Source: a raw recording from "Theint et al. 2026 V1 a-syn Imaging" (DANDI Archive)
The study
Thy1-jRGECO1a mice were injected in primary visual cortex (V1) with alpha-synuclein pre-formed fibrils, which seed aggregates, or with a control solution, and imaged awake through a cranial window over the following months.

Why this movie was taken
It is one of many recordings, of spontaneous activity or of responses to drifting gratings, collected to compare neuronal activity between groups and over time. Here mouse 866, awake and head-fixed, faces a black screen 5 months after injection; no stimulus is given. The file does not say which injection it received. The plane is in upper V1; depth is not given. jRGECO1a, a red calcium indicator, brightens in neurons and their processes when they fire; it does not report aggregates. Left: fluorescence, fixed contrast. Right: dF/F of the same field against each pixel's 30th percentile, smoothed, black 0% to white +60%; its faint flickering grain is photon noise. The clip is an excerpt of a longer recording: 150 frames, 0 to 59.6 s, each averaging 4 raw frames (0.4 s apart), so fast events are blurred. Frames are rigidly aligned; motion in depth remains and bleaching is uncorrected. Pixels 1.1 µm; each panel about 410 µm wide.

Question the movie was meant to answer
Which neurons or processes, if any, change in fluorescence without visual stimulation, and when, where and how strongly?

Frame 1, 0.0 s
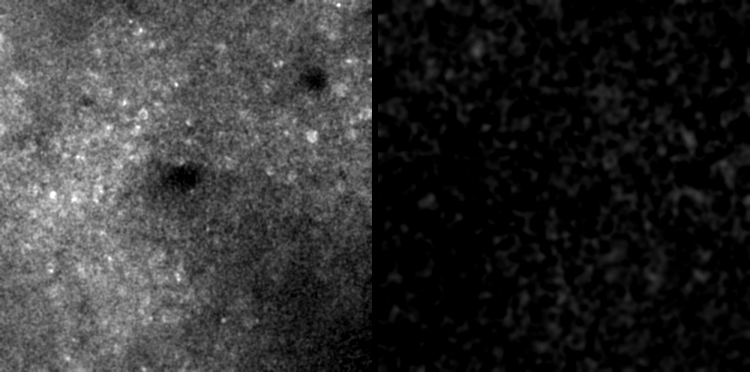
The tissue is upper V1 of an awake mouse, where Thy1 drives jRGECO1a mainly in excitatory pyramidal neurons. Many of the brighter profiles, such as the one below the upper dark gap, are rings about 10 to 13 µm across with darker centres, as expected of small pyramidal cell bodies whose nuclei exclude indicator. Between them dendrites and axons form a granular neuropil haze, with smaller spots that may be processes in cross-section. The two dark gaps are most likely blood vessels, which lack indicator; the dim region toward the lower corner on the vessel side may be shaded by a vessel above or hold less indicator.

When a neuron spikes, calcium enters through voltage-gated channels and binds jRGECO1a, which brightens within tens of milliseconds. In V1 of other Thy1-jRGECO1a mice the signal halves in only 0.11 to 0.18 s [PMC6181368], so a response lasting a second implies continued spiking. In darkness, V1 stays active through recurrent, thalamic and arousal-linked input, so the recording asks which elements fire without a visual drive. Seeded alpha-synuclein could alter this by disturbing synapses, but this mouse's injection is unknown and aggregates are invisible here.

At this moment the network is quiet at this sensitivity: dF/F stays near baseline, with faint grain and one slightly stronger patch among the left-hand processes that is too weak to call activity. Resting brightness reflects indicator content as well as calcium, so bright spots need not be firing.

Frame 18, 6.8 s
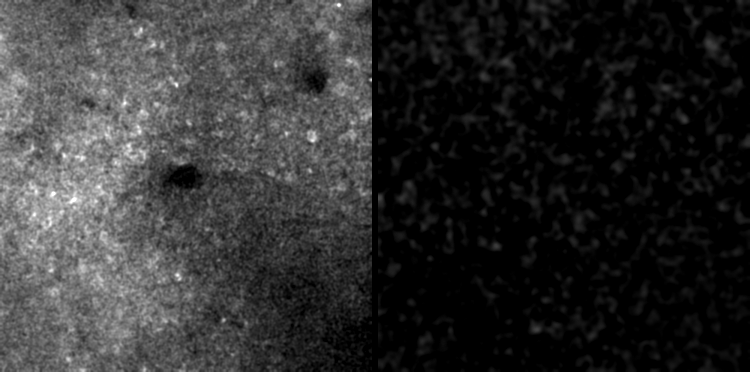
A few scattered neurons or processes fire briefly while the rest of the network stays near baseline. The first is a small spot at the edge of the shaded region, which jumps past the +60% ceiling at 0.8 s. A patch of soma size at the upper left rises with it and peaks at 1.2 s, while the round profile below the upper vessel and a small spot near the lower edge brighten more weakly over 0.8 to 1.6 s. The round profile's ring shape and modest rise fit a cell body.

The small spot, probably a dendrite, axonal swelling or very small soma, drops to a low level by 1.6 s, then climbs again to the ceiling at 2.4 to 2.8 s and is nearly gone by 4.4 s. Two peaks with a trough between them, outlasting jRGECO1a's fast decay, indicate two bouts of spiking. The lower-edge spot reappears weakly at 5.6 s. Near-coincident onsets could reflect shared input, but one episode cannot show this.

By 6.8 s, dF/F is back to grain, so the activity was sparse and transient.

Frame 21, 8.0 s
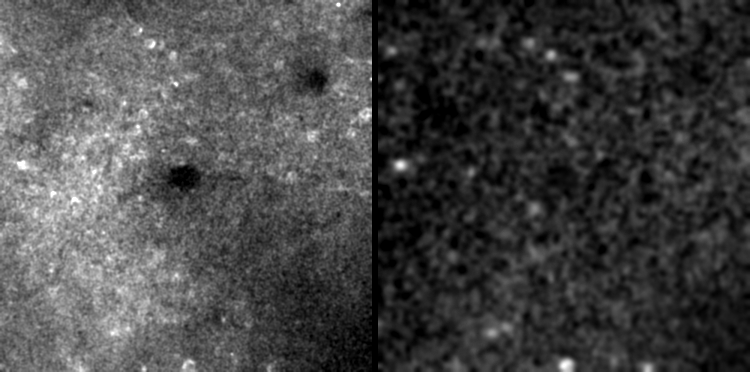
The tissue shifts from quiet to a broad rise in jRGECO1a signal, with a few much stronger sites, most likely a brief episode of shared activity. Neuropil dF/F climbs to about 13% at 7.2 s, peaks near 16% at 7.6 s and is down to about 10% at 8.0 s, rising across the tissue and nowhere clearly falling. Such a rise would need many axons and dendrites to be active together, as can happen with arousal or a movement of the animal; behaviour was not recorded in this clip.

A site near the left edge begins as a close pair at 7.2 s, nears the ceiling at 7.6 s and stays bright at 8.0 s. A spot above the central vessel is strongest at 7.2 s, while one near the top and a lower-left site peak at 7.6 s. At the lower edge, a ring about 14 µm wide brightens last, probably a soma whose nucleus excludes indicator.

The tissue slips sideways by about half a micrometre at the onset, so the brain does move. Yet the ringed cell bodies and vessels stay in view with unchanged contrast, so a change of focus probably adds little, though a very small one cannot be excluded.

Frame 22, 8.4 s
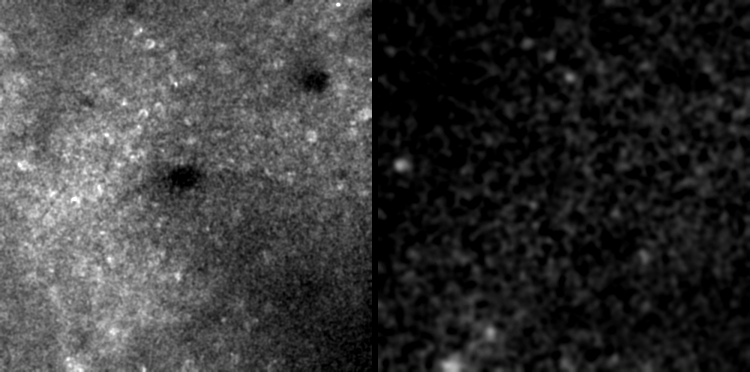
The broad rise falls from about 10% to 4% within 0.4 s, at the pace expected when shared firing stops. In other Thy1-jRGECO1a mice the signal in V1 neurons halves in 0.11 to 0.18 s [PMC6181368], so most of a response should be cleared between two of these frames. The ring-shaped probable soma at the lower edge drops from near the ceiling to about 20% in the same step; it fits clearance after a brief burst.

The site near the left edge fades more gradually and stays clearly raised, which suggests that its spiking continues or tapers off instead of stopping at once. At the lower left edge, a cluster of processes or a soma newly brightens strongly while the haze falls, below a second spot that has been raised since the previous frames. Their activity peaks or persists after the neuropil peak, so this is probably local, later firing; the profile below the upper vessel and other landmarks remain in place.

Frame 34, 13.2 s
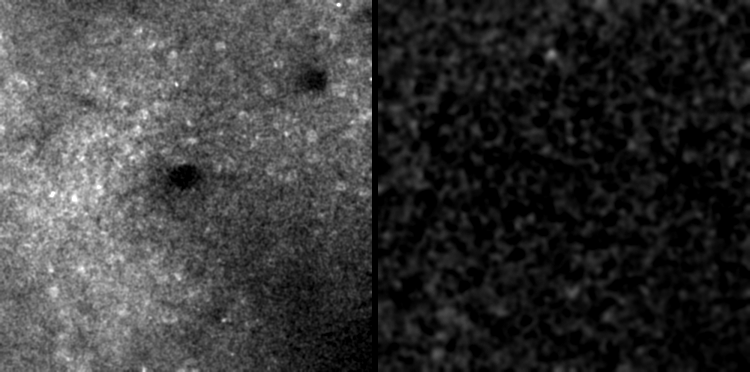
The network returns to sparse, brief activity. The site near the left edge is faint by 9.2 s and gone by 9.6 s, as expected once its spiking ends and calcium is cleared. The lower-left cluster is still clear at 8.8 s, falls to haze by 9.2 s and leaves only a weak trace at 10.0 s, which fits the end of local firing.

A small process or soma beside the upper vessel becomes active at 8.8 s as these sites fade, is weaker at 9.2 s and quiet by 10.0 s, then rises weakly once more at 10.4 s. At that moment a different element near the left edge flashes briefly, about 15 µm from the earlier one, and is gone in the next frame. Two weaker spots at 11.6 s, one beside the shaded region and one at the lower edge, are gone by 12.4 s, so they may be brief firing at most.

At 13.2 s neuropil dF/F lifts slightly, to about 4%, and a spot near the top brightens to well above it. Its early rise against nearly quiet neuropil suggests that this element starts firing before its surroundings.

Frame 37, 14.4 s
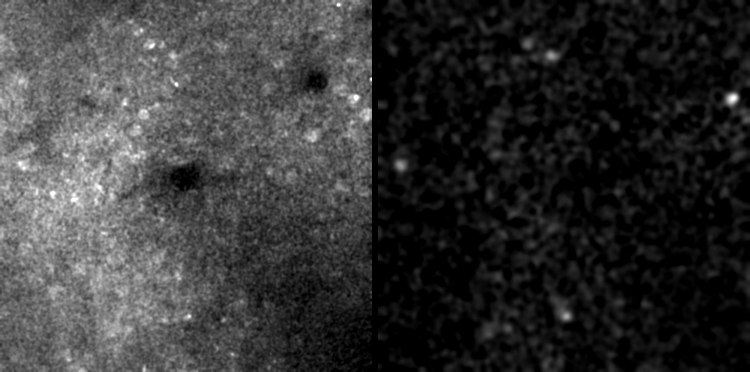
A second broad rise peaks at 13.6 s, lifting jRGECO1a signal by about 14% across most of the neuropil, then halves with each frame to about 3% by 14.4 s. Calcium clearance after a brief episode of shared activity can account for a fall this fast, and no part of the tissue dims as the rest brightens. The cell bodies keep their sharpness, so focus change probably contributes little.

Individual elements follow different time courses. The spot above the central vessel shows only at 13.6 s, whereas a lower-left spot is strongest then, slightly weaker at 14.0 s and nearly gone by 14.4 s. The spot near the top stays bright from 13.6 to 14.4 s. A site beside the upper vessel reaches the ceiling at 14.0 s, after the neuropil peak, and stays bright; one near the left edge also peaks then and fades gradually. The left-edge, top, lower-left and central-vessel sites were also active in the first broad rise, so the same elements may be recruited again. A separate lower spot appears at 14.4 s after the broad rise has ended, favouring local firing.

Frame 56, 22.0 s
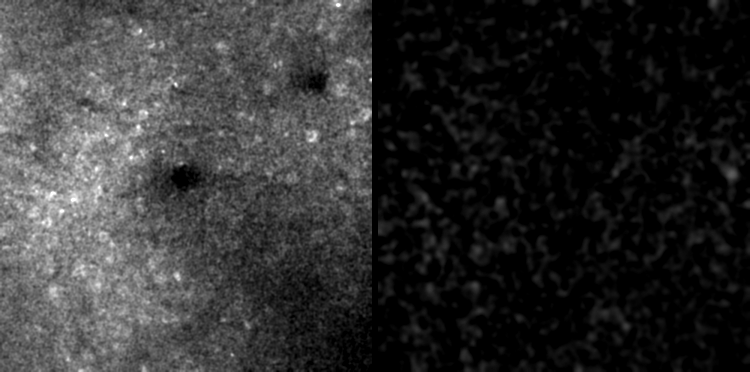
The network returns to sparse, asynchronous activity: single somata or processes brighten at different times, mostly in the left-hand tissue, without another broad neuropil rise of the earlier size. By 15.6 s most sites left from the second broad rise are gone or faint. The lower spot is still raised then and lost by 16.8 s. Its roughly 2 s signal outlasts jRGECO1a's decay, so it probably kept spiking.

Two sites near the left edge rise by 16.8 s, distinct from the earlier one. One, a ring about 12 µm wide and so probably a soma, stays raised until about 18.8 s, suggesting sustained or repeated spiking rather than a single spike. A lower-left site is weak at 16.8 and 18.4 s, undetectable at 19.6 s, then near the ceiling at 20.8 s, so the same element probably fired again. Other small sites brighten only at 19.6 s, left of the central vessel, or at 20.8 s, at the upper left.

The vessels keep similar outlines through the later events, so separate firing explains them better than a shared shift of the tissue. By 22.0 s, dF/F is near baseline.

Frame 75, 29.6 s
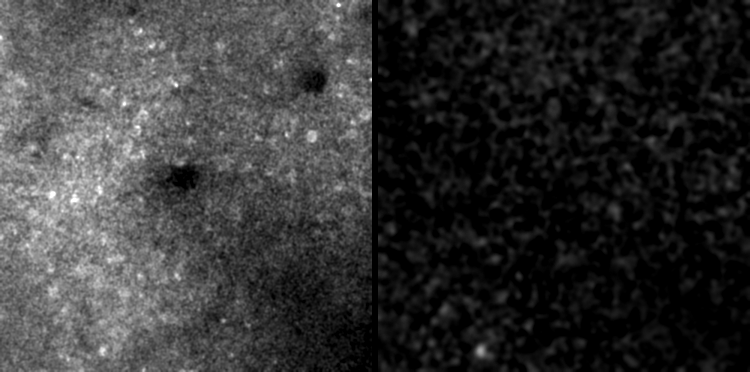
Activity stays sparse, passing between separate neurons or processes with no broad, synchronous rise. The strongest event begins at 22.4 s, when one element in the left-hand tissue, the same ring-shaped probable soma that was active from about 16.8 to 18.8 s, rises again, and it nears the ceiling at 23.2 s while its neighbours stay quiet. Its compact core has a fainter extension on one side, possibly a proximal dendrite. It is weak at 24.4 s and barely a trace at 25.6 s; a signal outlasting 1.5 s in so fast an indicator means a burst or continued spiking.

A second, weak site at 24.4 s may be brief firing. Neuropil lifts by only 4 to 5% at 26.4 and 27.6 s, with little at 27.2 s. From 28.0 s two left-hand sites rise moderately, one near but distinct from the earlier element and one close to the lower edge, the first lasting to 29.2 s and the second gone by then. At 29.6 s another element along that edge brightens about 45 µm away. The staggered timing argues for separate local firing.

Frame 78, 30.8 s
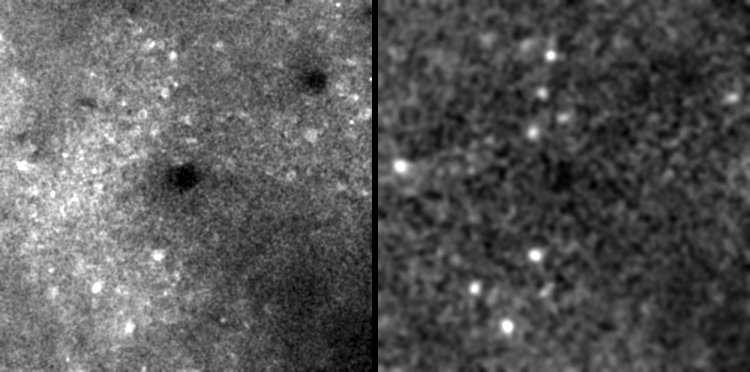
The network moves from one or two active elements to a third broad jRGECO1a rise, probably mainly shared firing. The element along the lower edge stays raised at 30.0 s and has fallen by half at 30.4 s, consistent with calcium clearing. Neuropil is quiet at 30.0 s, about 5% at 30.4 s and about 17% at 30.8 s.

At 30.4 s, one lower-left soma or process rises moderately and a spot near the top more faintly. Both are much brighter at 30.8 s, so they probably began firing before the peak of the broad rise. At 30.8 s two other lower-left sites and one near the left edge abruptly reach the ceiling, with weaker spots above the central vessel, as neuropil lifts almost everywhere. The left-edge, top and central-vessel sites and one of the lower-left sites also lit in the two earlier rises, as a recurring group driven by shared input would.

The tissue shifts sideways by about half a micrometre, so the animal may be moving, and arousal may be part of the drive. The ringed cell bodies keep their contrast, however, so entry of new cells into focus is a poor explanation for these sites.

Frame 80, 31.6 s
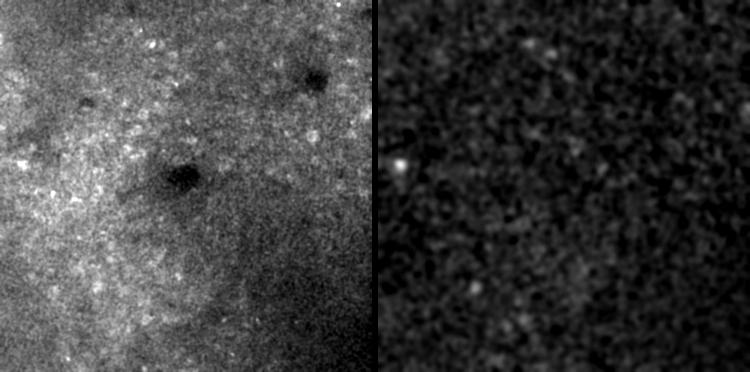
The third broad rise declines over about 0.8 s without quite ending, and a few elements outlast it. Neuropil dF/F falls from about 17% to 11% at 31.2 s and 7% at 31.6 s, slower than jRGECO1a alone would decay, so some shared activity probably continues. The cell bodies stay sharp throughout, which leaves little need for a return from another depth.

The sites separate by time course. One lower-left site drops from the ceiling to a faint smear by 31.2 s, and the spots above the central vessel also weaken; a halving time of 0.11 to 0.18 s, measured in other Thy1-jRGECO1a mice [PMC6181368], allows such losses once firing stops. The left-edge site stays at the ceiling at 31.2 s and remains bright at 31.6 s, and the spot near the top is still strong at 31.2 s, so both probably keep bursting. Another lower-left site weakens at 31.2 s but persists, which also implies some further spiking. The lowest site fades beside a neighbour raised only at 31.2 s. That neighbour coincides with a ring about 12 µm wide, so it is probably a separate soma firing briefly.

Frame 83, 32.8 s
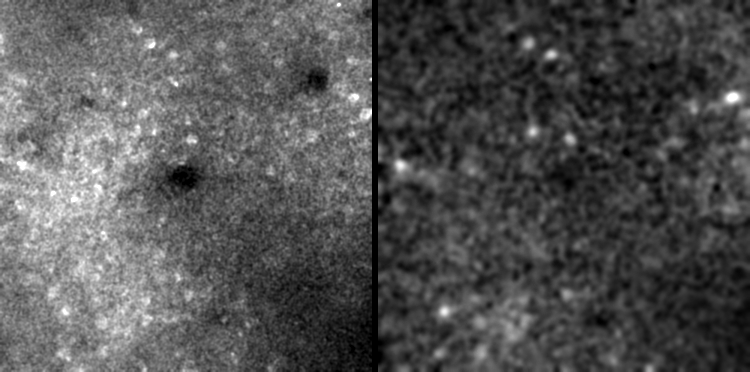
A few separate neurons or processes fire in a staggered sequence, then a fourth broad jRGECO1a rise develops from the remainder of the third. Two sites near the top, about 30 µm apart and faint at 31.6 s, brighten together at 32.0 s, one to the ceiling. Both are strong at 32.4 s and fading by 32.8 s. Each is soma-sized, about 11 to 12 µm, and one is a clear ring, so they are probably two cells with common input. A site beside the upper vessel starts faintly at 32.0 s, reaches the ceiling at 32.4 s and stays bright.

The left-edge site has stayed bright for about 2 s, indicating continued or repeated spiking, while the lower-left signal left from the third rise is gone by 32.0 s.

Neuropil lifts from about 8% at 32.0 s to 11% at 32.4 s and 15% at 32.8 s. By then two spots above the central vessel and another lower-left site have appeared. Local elements therefore fire before the neuropil peaks. The tissue slips sideways by roughly half a micrometre at 32.4 s, so some movement accompanies the rise, but cell bodies keep their contrast and shared activity is the better explanation.

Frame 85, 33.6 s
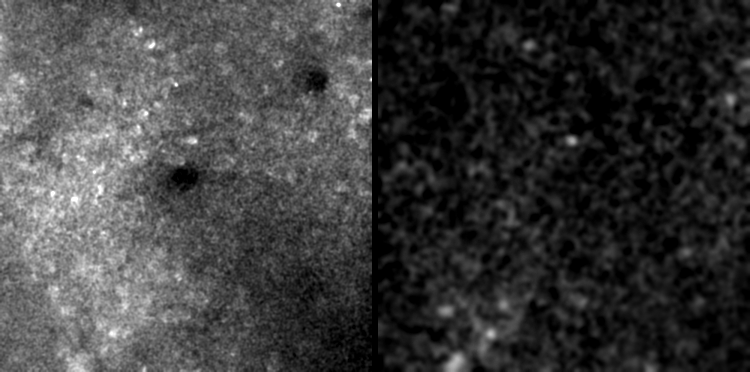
The fourth broad rise falls, leaving a small lower-left group of neurons or processes active. Neuropil dF/F drops from about 15% to 11% at 33.2 s and 6% by 33.6 s, a decline calcium clearance can easily keep up with.

One spot above the central vessel and one of the paired sites near the top weaken sharply by 33.2 s, while their partners persist. This further suggests that the top pair are two cells. The left-edge site fades stepwise and is nearly gone by 33.6 s, as calcium would while firing tapers off; the site beside the upper vessel is also much reduced.

One lower-left site stays strong at 33.2 s, then weakens. Meanwhile a patch at the lower-left edge and a small spot above it brighten against falling neuropil, favouring local firing. The same patch and spot were active as the first broad rise collapsed at 8.4 s, so these elements may tend to fire late, after the shared activity has peaked. The surrounding cell bodies do not shift or blur, so passage of these elements through focus is a weaker explanation.

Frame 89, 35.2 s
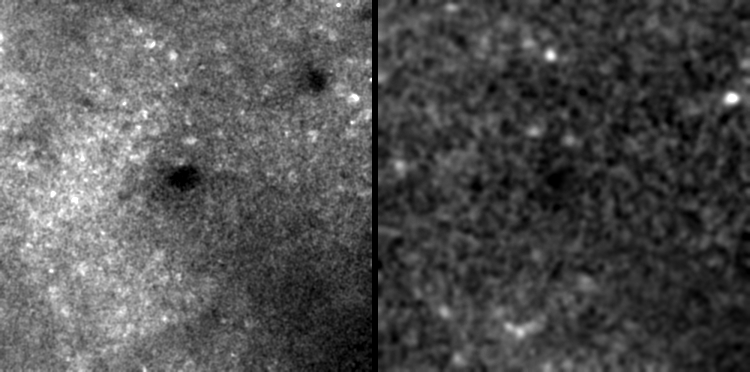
The network falls quiet, then separate neurons or processes fire again as a fifth, slower neuropil rise builds. By 34.0 s the lower-left group leaves only a weak residue and nearly everything else is at baseline.

One of the paired sites near the top then rises alone at 34.4 s, dims at 34.8 s and nears the ceiling at 35.2 s while its partner stays weak. Two bouts of spiking would explain this and further suggest that the pair are separate cells. The site beside the upper vessel rises at 34.8 s and reaches the ceiling at 35.2 s, probably firing again, while a site near the left edge peaks at 34.8 s and is already fading. A curved profile about 40 µm long appears near the lower edge, too long for one soma and perhaps a dendrite in the plane.

Neuropil climbs stepwise from about 3% to 14% over 1.2 s. A ramp this slow, with single elements firing on the way up, is what gradually recruited shared activity would produce, perhaps with arousal.

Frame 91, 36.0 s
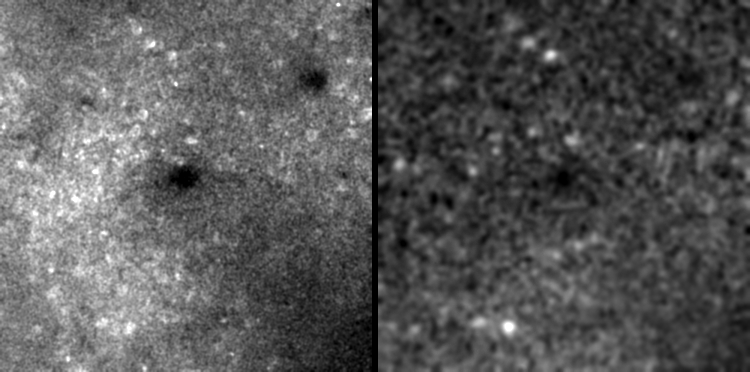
The fifth neuropil rise continues and becomes uneven as local firing goes on. Neuropil reaches about 17% by 36.0 s, with lower tissue lifted more than upper tissue. Stripes beside the central vessel suggest the brain moved slightly during scanning, which rigid alignment cannot correct, but the cell bodies keep their contrast, so movement probably accompanies the activity without causing most of it.

The site beside the upper vessel stays near the ceiling at 35.6 s, then drops to a faint trace above the haze by 36.0 s, as fast calcium clearance allows once firing stops. The paired sites near the top part ways again: one dims at 35.6 s as its partner holds or brightens, then recovers by 36.0 s, which fits separate firing. The curved profile near the lower edge fades, and a compact spot at one end reaches the ceiling at 36.0 s. This element also fired at 30.8 s and is about 14 µm wide, so it is probably a soma, and the curved profile could be its dendrite.

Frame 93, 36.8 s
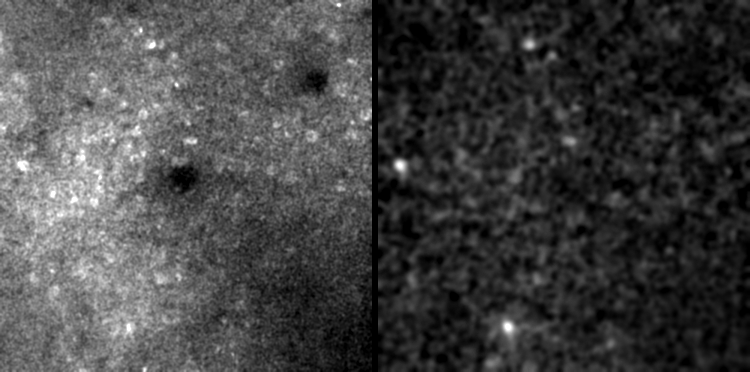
The neuropil surges to about 23% at 36.4 s, the strongest rise yet, then falls to about 9% by 36.8 s, leaving two strongly active elements. A drop of this size in 0.4 s fits jRGECO1a's fast decay when widespread firing stops together. The profile below the upper vessel is as bright as before and only stands out less against the raised haze, so it gives no sign of leaving focus. Two hazy patches below the central vessel, and a spot with a thin process beside it, appear mainly at 36.4 s. One of the patches also lit at 30.8 s, so at least that one probably fired.

The site near the left edge, modest at 36.0 s, reaches the ceiling at 36.4 s and stays bright as the haze falls, as expected of a burst. The compact element near the lower edge stays strong throughout, indicating sustained or repeated firing. A faint streak beside it at 36.8 s could be its dendrite.

The paired sites near the top are both bright at 36.4 s, then one loses most of its signal while its partner stays moderately raised, again suggesting separate cells.

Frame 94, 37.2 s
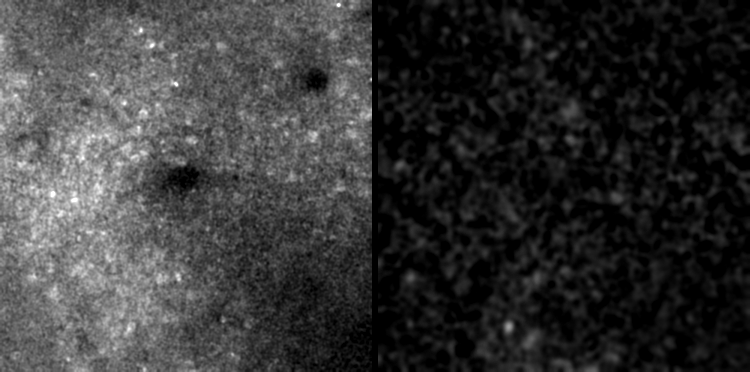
The network falls nearly silent, and the last two strongly active elements lose most of their signal together. The compact element near the lower edge drops from near the ceiling to a moderate level and its faint streak is lost. The left-edge site falls from the ceiling to a faint trace within 0.4 s. Both fit calcium being cleared once sustained firing stops, because jRGECO1a signals in Thy1 mice halve in less than 0.2 s [PMC6181368]; the stepwise fades seen earlier at the left-edge site then probably reflect spiking that tapered off, and this one spiking that ended abruptly.

Neuropil dF/F drops to about 3% across the field at the same time. The two cells and the surrounding axons and dendrites thus switch off almost together, as expected if a shared drive ended. The profile below the upper vessel and other cell bodies stay distinct. The remaining site of the pair near the top also fades nearly to baseline, and no new element clearly fires.

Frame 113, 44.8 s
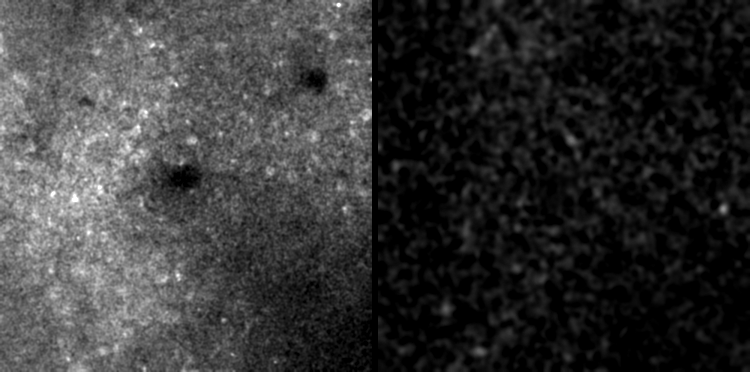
The network stays in a sparse state for more than 7 s, with single neurons or processes firing in turn and no broad neuropil rise. The compact element near the lower edge is lost by 37.6 s. At the upper left, an element rises at 38.0 s, peaks at 38.8 s and fades after 39.2 s.

A round profile just above the central vessel rises moderately at 39.6 s, declines by 40.8 s, and rises again at 43.6 s. Repeated brightening against quiet neuropil favours two bouts of firing by one element. It is one of the spots seen above this vessel during the broad rises, so those flashes were probably activity too.

Sites at the upper left and beside the upper vessel brighten weakly at 40.8 s. At 42.4 s an element at the lower edge nears the ceiling beside a weaker neighbour, which itself reaches the ceiling at 42.8 s. The strongest event is at 44.0 s, when another lower-left element, about 12 µm wide, reaches the ceiling alone and falls by about half by 44.4 s. A ring-shaped probable soma beside the shaded region is raised from 42.8 to 44.8 s. Landmarks stay steady, so firing is the likelier cause.

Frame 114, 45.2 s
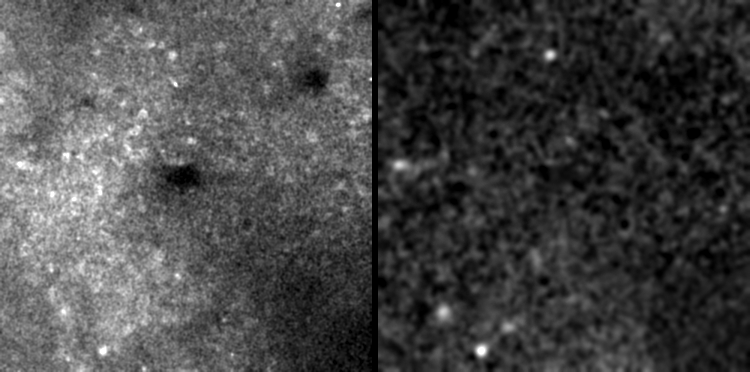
Several separate neurons or processes now fire nearly together, ending the one-at-a-time pattern. Within 0.4 s, a spot near the top and one at the lower edge approach the ceiling, while a left-edge site and a lower-left site brighten strongly and a weaker spot joins them. The lower-left site was at the ceiling at 44.0 s and only weakly raised at 44.8 s, so this is a second bout; the lower-edge site was also faintly raised beforehand. A faint, curving trail about 50 µm long leads from the left-edge site, perhaps its dendrite or axon carrying the same calcium signal. The ring-shaped soma beside the shaded region fades.

Neuropil lifts to about 10%, more in the lower tissue than in the upper. The left-edge and top sites and the weaker lower spot were also bright in the earlier broad rises, so shared, perhaps arousal-linked, input is probably recruiting the same elements again. The profile below the upper vessel stands out less against this haze, but the other cell bodies keep their contrast, so a depth shift is not needed to explain the joint onset.

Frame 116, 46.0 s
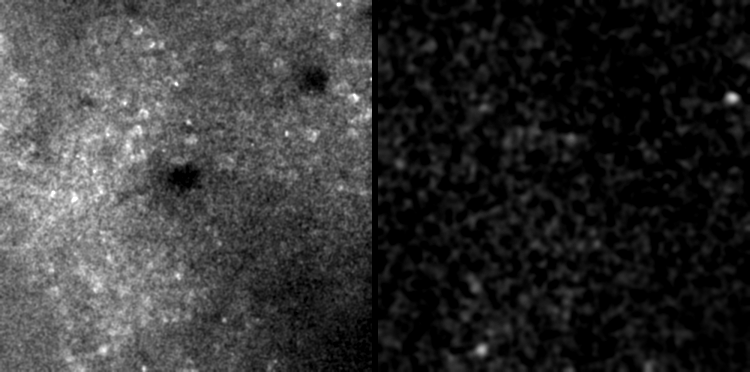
The near-coincident firing breaks up, and a further element joins late. Beside the upper vessel, a compact neuron jumps from near baseline to the ceiling at 45.6 s and is still bright at 46.0 s. Its roughly 13 µm profile fits a small soma. It rises as its neighbours stay quiet and outlasts the haze, so it probably fires a burst. The same site also peaked just after the neuropil in the second broad rise, so a late start may be typical of it.

The lower-edge site declines stepwise, as expected while its firing tapers off and calcium is cleared. The left-edge site stays strong at 45.6 s but falls to a low level by 46.0 s. Its curving trail is already lost at 45.6 s, so a link between them remains unproven. The lower-left site loses more than half its signal within 0.4 s, while the spot near the top fades slightly at 45.6 s and is gone by 46.0 s; both are within jRGECO1a's decay speed.

Neuropil is still lifted by about 8% at 45.6 s, then falls to 2% by 46.0 s, again fast enough to be calcium clearance after shared activity ends.

